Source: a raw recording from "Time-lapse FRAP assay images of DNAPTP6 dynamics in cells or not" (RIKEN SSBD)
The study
DNAPTP6 (SPATS2L) is a stress-granule protein that binds RNA G-quadruplexes (rG4). The cell-free movies show condensates of purified protein: three FRAP recordings (protein alone, with the rG4 oligomer TERRA, or with the non-rG4 control mTERRA) and one time-lapse without bleaching. Bleach spot size and pulse number differ between the FRAP recordings.

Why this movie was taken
It is the protein + TERRA condition, collected to examine protein mobility within condensates. The acquisition name indicates 30 uM protein, 300 ng TERRA and 40 mM NaCl. Grey is fluorescein-labelled DNAPTP6 (488 nm); the RNA is not shown. Single panel, one confocal plane, 63x/1.4 oil; 0.0202 um per pixel, field 11.9 um wide. 60 frames, 0 to 287.1 s: frames 1-5 (0-20 s, 5 s apart) are pre-bleach; frames 6-9 are at 23.3, 26.6, 29.8 and 32.1 s; later frames are 5 s apart. Three 1.06 s bleach pulses, inferred to fall just before frames 6, 7 and 8, targeted two 0.68 um spots: 33% from left, 34% from top; and 64% from left, 31% from top. Post-bleach starts at frame 8. Frames were binned, lightly smoothed and given one fixed contrast, without correction for drift, focus or fading; the brightest raw pixels are saturated. Temperature and time since mixing are unknown.

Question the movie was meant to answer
How does DNAPTP6 fluorescence in the two targeted spots, and in the rest of the condensates, behave over time after bleaching in the presence of TERRA?

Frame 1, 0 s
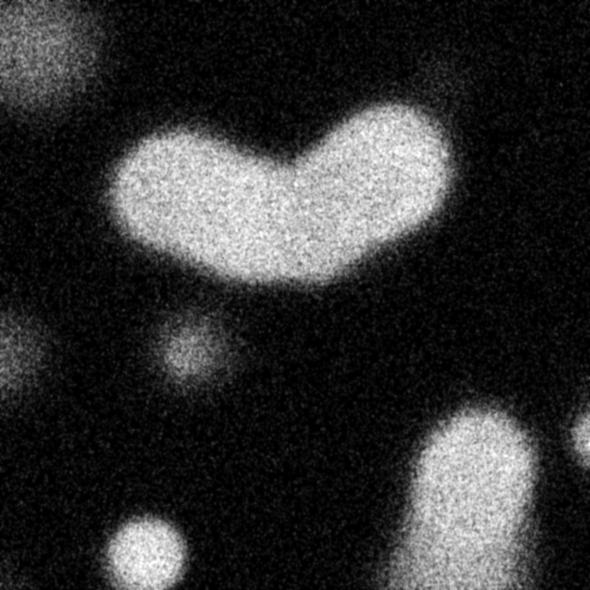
Purified DNAPTP6 has separated from solution into protein-rich condensates, here in the presence of TERRA, a telomeric-repeat RNA whose G-quadruplexes the protein binds. In systems like this, many weak protein-protein and protein-RNA contacts hold the dense phase together, and how quickly those contacts break and reform sets whether it flows like a liquid or sets like a gel. TERRA could bridge several protein molecules, but it is not imaged, so its presence inside is assumed.

The labelled protein is strongly concentrated in the condensates, leaving the surrounding solution nearly dark, and it fills each one evenly with no visible core or shell, although saturation could hide slight differences. The largest condensate, about 7 µm long, is bent with a sharp notch between two arms. Surface tension would round a freely flowing drop, so this shape probably records droplets that joined without relaxing, though one frame cannot exclude recent fusion or adhesion to the glass. A smaller neighbour is round, and the dim, diffuse bodies probably lie out of focus.

Bleaching will darken DNAPTP6 at one spot in each arm. Refilling would show that unbleached protein moves in; lasting dark spots would mean it is held in place.

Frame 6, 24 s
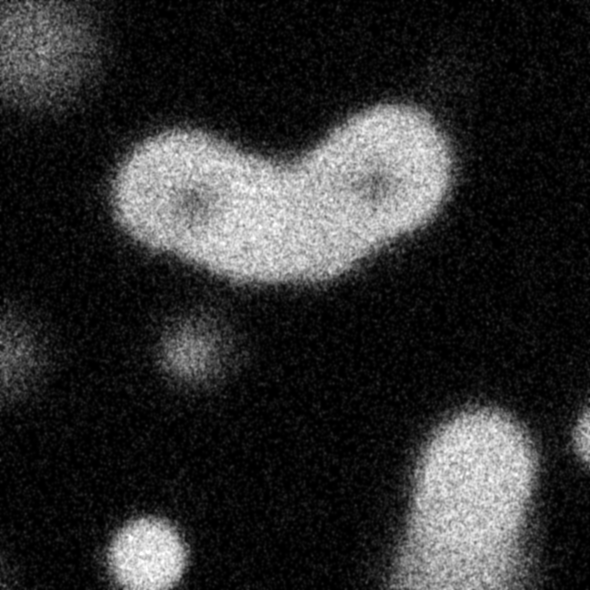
The first bleach pulse has destroyed fluorescein on part of the DNAPTP6 in each arm of the bent condensate. The protein itself is probably still there but no longer visible, so the two dim patches mark bleached molecules rather than holes. Both centres keep about 60% of their earlier signal: a single short pulse spared many labels, and some bleached and unbleached protein may already have mixed. Each patch fades gradually into its surroundings, but at half depth it is only about 0.7 µm wide, close to the 0.68 µm target, so bleached protein did not travel far during the pulse and the scan that followed. With two more pulses due, this is not yet a measure of mobility.

In the 20 s before bleaching, the condensates kept their brightness to within about 2%, so imaging light alone caused little visible fading, though saturation could mask a small loss. The bent condensate also kept its notch, which makes rapid liquid fusion less likely and fits slow relaxation, although adhesion to the glass could also hold the shape.

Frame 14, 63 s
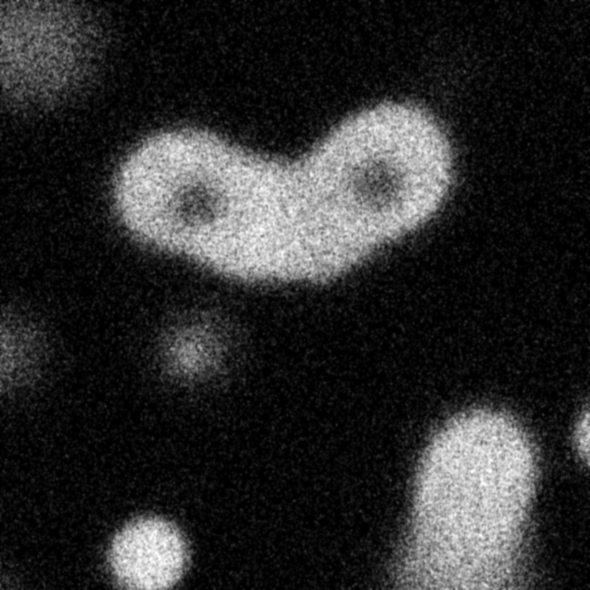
DNAPTP6 is exchanging only slowly between the bleached spots and the protein around them. The remaining two pulses deepened both centres to about 37% of their starting signal and widened the spots to about 0.9 µm, as repeated exposure at the beam's edge would. Over the next 33 s the centres climb to about 44%, roughly a tenth of the lost signal, while the spots keep their width. In a fluid condensate, unbleached protein from the same arm would be expected to refill a spot this small within seconds. Most DNAPTP6 here is therefore probably held in long-lived contacts, as in a very viscous or gel-like network, with a little exchange still going on. TERRA could be crosslinking it, but only the protein-alone and mTERRA recordings can test that.

The unbleached middle of the bent condensate stays almost constant after the pulses, so imaging loss is not hiding a large recovery. The bent condensate's lasting notch also fits slow internal rearrangement.

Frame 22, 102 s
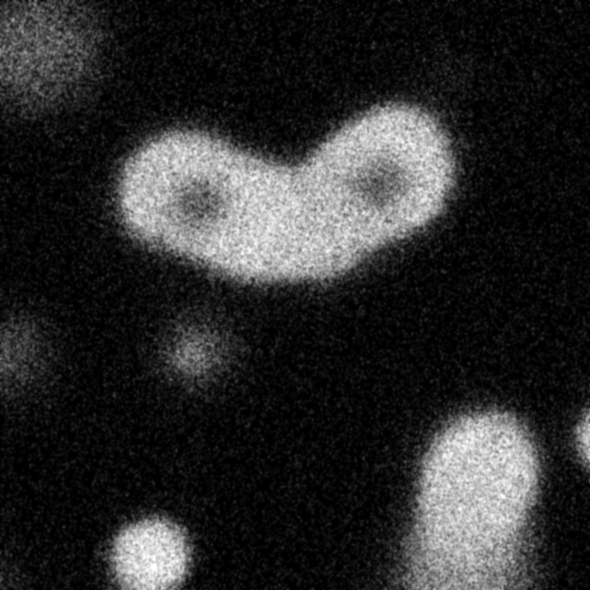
DNAPTP6 keeps trickling back into the bleached spots: about 70 s after the last pulse, both remain distinctly dark, but their centres have risen together from about 44% to about 49% of the starting signal. That is about a fifth of what was lost. The rise is easily missed in single frames, where it is close to the flicker, but it appears in both arms when neighbouring frames are averaged. Most of the bleached molecules probably remain where they were marked.

Because less than half the lost signal has returned across a spot this size, effective diffusion is below about 0.001 µm²/s, far slower than in many fluid protein condensates. The frames cannot yet separate a uniformly slow fluid from a gel with a mobile fraction; the first should make the spots wider as they fill, the second should leave a lasting deficit. So far the spots are no wider.

The bent condensate keeps its notch, and its spots shift slightly with it and its neighbours, which is field drift rather than internal flow.

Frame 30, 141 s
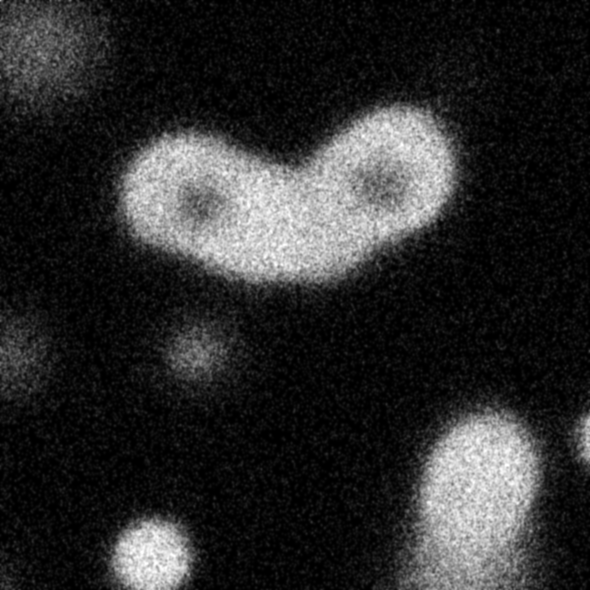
DNAPTP6 continued to return slowly to both bleached spots over these 39 s. About 110 s after the last pulse, the spots are still distinct, but their centres now hold about 54% of the starting signal, so roughly a quarter of the loss has been made good. Both arms brighten alike, making an unusual local patch of protein an unlikely cause.

The way the spots fill is informative. If bleached molecules were simply diffusing outward within the plane, each spot would widen and the protein just around it would dim. Instead the spots keep a width of about 0.9 µm and their surroundings brighten a little. Unbleached protein could be arriving from above and below the imaged plane or from the dilute solution, or some fluorescein could be regaining its emission without any protein moving. Most of the bleached protein still seems to be held, and the persistent notch also fits slow rearrangement. TERRA's contribution remains untested here.

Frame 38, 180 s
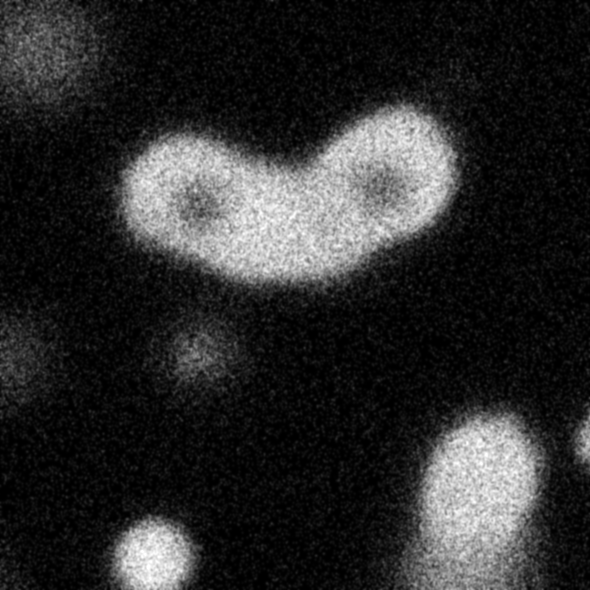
DNAPTP6 is still returning, slowly and in part. Nearly 150 s after the last pulse, both bleached spots remain distinct, but their centres have reached about 57% of the starting signal, close to a third of what was lost, with no widening. Most bleached molecules are therefore probably still near where they were marked, while a minority has been replaced or has regained its fluorescence.

The condensate's shape gives a separate clue. A notch about a micrometre deep has not filled in over 180 s, whereas four well-studied kinds of condensate droplets of similar size fuse within about 2 s (PMC8514506). Slow exchange and slow reshaping together favour a gel-like or extremely viscous network, although adhesion to the glass could account for the shape alone, and whether TERRA slows the protein remains untested here.

The out-of-focus bodies have dimmed and the round condensate's outline has begun to shrink slightly, probably because focus is drifting, which could now affect small changes in spot depth.

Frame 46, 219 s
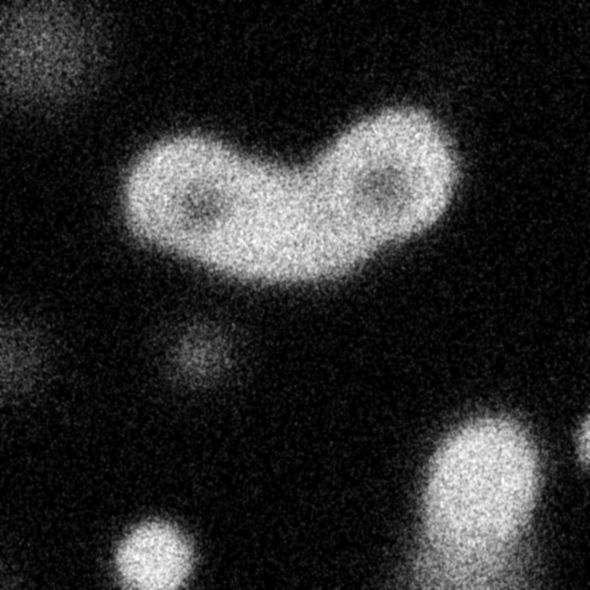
DNAPTP6 recovery goes on but is slowing. About 190 s after the last pulse, a distinct dark spot remains in each arm, and the centres have edged up to about 59% of the starting signal, a little over a third of the loss. If all of this were protein diffusing within the plane, it would need an effective diffusion coefficient near 0.0003 µm²/s, but the spots have not widened as that would require. Most contacts holding the protein probably last for minutes or reform before it can move far.

Bleaching itself could also have fixed some protein: excited fluorescein can generate reactive oxygen, which might crosslink DNAPTP6 within the spots. The notch, however, was there before bleaching and still has not filled in, so slow rearrangement probably extends beyond the bleached areas, unless adhesion to the glass holds the shape. The protein-alone and mTERRA recordings could show whether TERRA matters, once their different bleach settings are taken into account.

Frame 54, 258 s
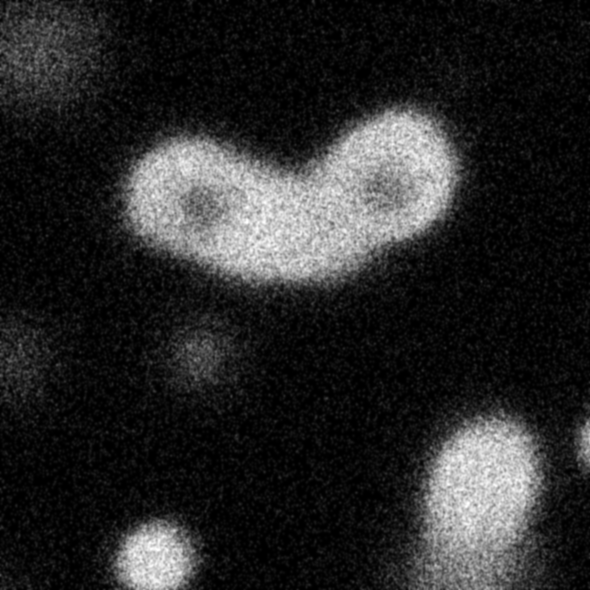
DNAPTP6 is recovering only slightly now. Nearly 230 s after the last pulse, a dark spot persists in each arm, its centre at about 61% of the starting signal and its width unchanged, so the bleached molecules are probably still mostly near where they were marked. This slowing suits a limited mobile fraction better than steady mixing, but a slow tail remains possible.

The condensates show no sign of real growth or fusion. The small round one has lost about 5% of its apparent diameter while its rim has blurred, its interior has stayed nearly as bright, and the out-of-focus bodies have dimmed to about 60%. A slow change of focal plane explains all of these together better than protein dissolving away, so net transfer through the dilute solution cannot be judged from size here. The bent condensate keeps its notch. The small condensate's roundness does not by itself argue for a fluid interior: it could have rounded up while younger and more fluid, then stiffened. The bent one may have joined after that stiffening began, but its formation was not filmed.

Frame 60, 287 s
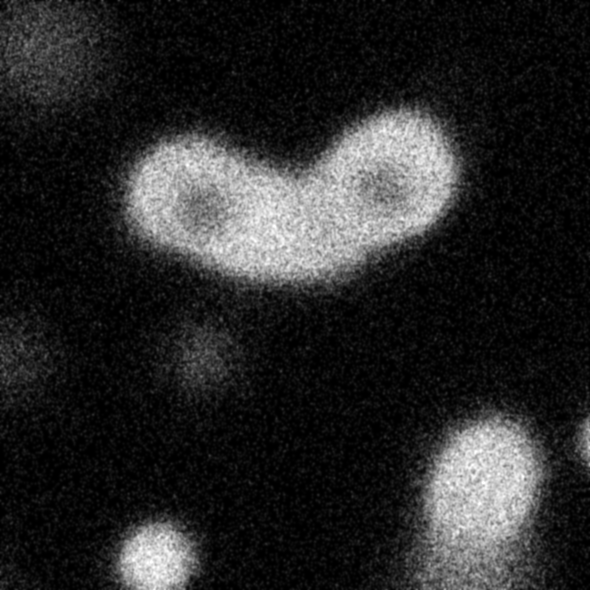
DNAPTP6 had recovered only in part by the end of the recording. About 257 s after the last pulse, both arms still carry a distinct dark spot, but the centres have climbed from about 37% to about 62% of the starting signal, some two-fifths of what was lost, with no widening of the spots. The middle of the bent condensate shows almost no fading, and its notch is as deep as at the start.

For this condition, then, most of the bleached protein probably stays near where it was marked for over four minutes, while a minority exchanges slowly. Focus drift and returning fluorescein emission may account for part of the rise. Long-lived contacts in a gel-like or extremely viscous network remain the best explanation. In cells, the stress-granule proteins TIA1 and G3BP1 exchange with half-lives of 2-3 s, whereas RNA-binding proteins such as IGF2BP1 are far less dynamic (PMC4344486). Chaperones and ATP-driven remodelling, thought to help keep granules dynamic, are presumably missing from this purified system, so the slow state need not carry over to cells. It could come from TERRA crosslinking, from DNAPTP6 itself, or from ageing since mixing, and this movie alone cannot separate them.

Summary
Purified DNAPTP6 forms protein-rich condensates, probably held together by many weak protein-protein and protein-RNA contacts; TERRA was added but not imaged. From 0 to 20 s the labelled protein filled each in-focus condensate evenly, including a notched, bent one about 7 µm long and a smaller round one. Three pulses between about 20 and 30 s bleached fluorescein on protein in each arm of the bent condensate, leaving the centres at about 37% of their starting signal. Both then brightened slowly and together, to about 44% at 63 s, 54% at 141 s, 59% at 219 s and 62% at 287 s, while the spots stayed distinct and about 0.8-0.9 µm wide. Most bleached molecules therefore probably stayed near where they were marked for over four minutes, while a minority exchanged. The notch did not fill in. Together these fit a gel-like or extremely viscous network. Out-of-focus bodies dimmed steadily and in-focus outlines shrank slightly with blurring rims, probably through focus drift, which limits how small changes can be read.

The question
DNAPTP6 in the two bleached spots recovers slowly and partially in the presence of TERRA: about two-fifths of the lost signal returns in 257 s, fastest early on and slowing later, with no clear plateau. The unbleached middle of the bent condensate stays within a few percent of its starting brightness, and the round condensate loses about 3%. Even complete mixing would dim the bent condensate by only about a tenth, so its brightness says little about mobility; the persistent spots are the stronger evidence. Saturation, focus drift and any return of fluorescein emission make the recovered fraction approximate, and half the loss had not returned, so there is no half-time.

The companion recordings, one condensate each, do not show a slowing specific to the G-quadruplex. With mTERRA, the spot rises from about 44% to 62%, about a third of its loss, at steady focus, which also suggests that such slow recovery is not just defocus. Protein alone rises from about 46% to 86%, about three-quarters. Faster exchange without RNA is possible, but that spot was smaller and more lightly bleached, and its focus drifted.

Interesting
1. The bent condensate keeps its notch throughout, about 1 µm deep at both start and end, suggesting that droplets joined but stalled before rounding. I am fairly sure the notch persists, but less sure why, since adhesion to the glass could hold it. Filming fusion from mixing onward, on passivated glass and at several ages, would test this.

2. The spots fill without widening, and the protein just around them brightens slightly instead of dimming. Simple diffusion within the plane, which would need about 0.0003 µm²/s to refill the centres, predicts the opposite. Protein may enter from above, below or the solution, or some fluorescein may recover its emission. Confidence is moderate that the filling is real and low about its route. Bleaching a whole condensate, bleaching half of one, and bleaching fixed condensates, with focus lock and unsaturated intensities, would separate these.

3. The condensate opposite the small round one has a sharp end joined to a dimmer, blurred part, possibly a chain of stuck droplets rising out of the focal plane. If so, incomplete fusion is common here. Confidence is moderate to low; three-dimensional imaging of many condensates, with labelled TERRA, would show their shapes and whether RNA gathers at the junctions.

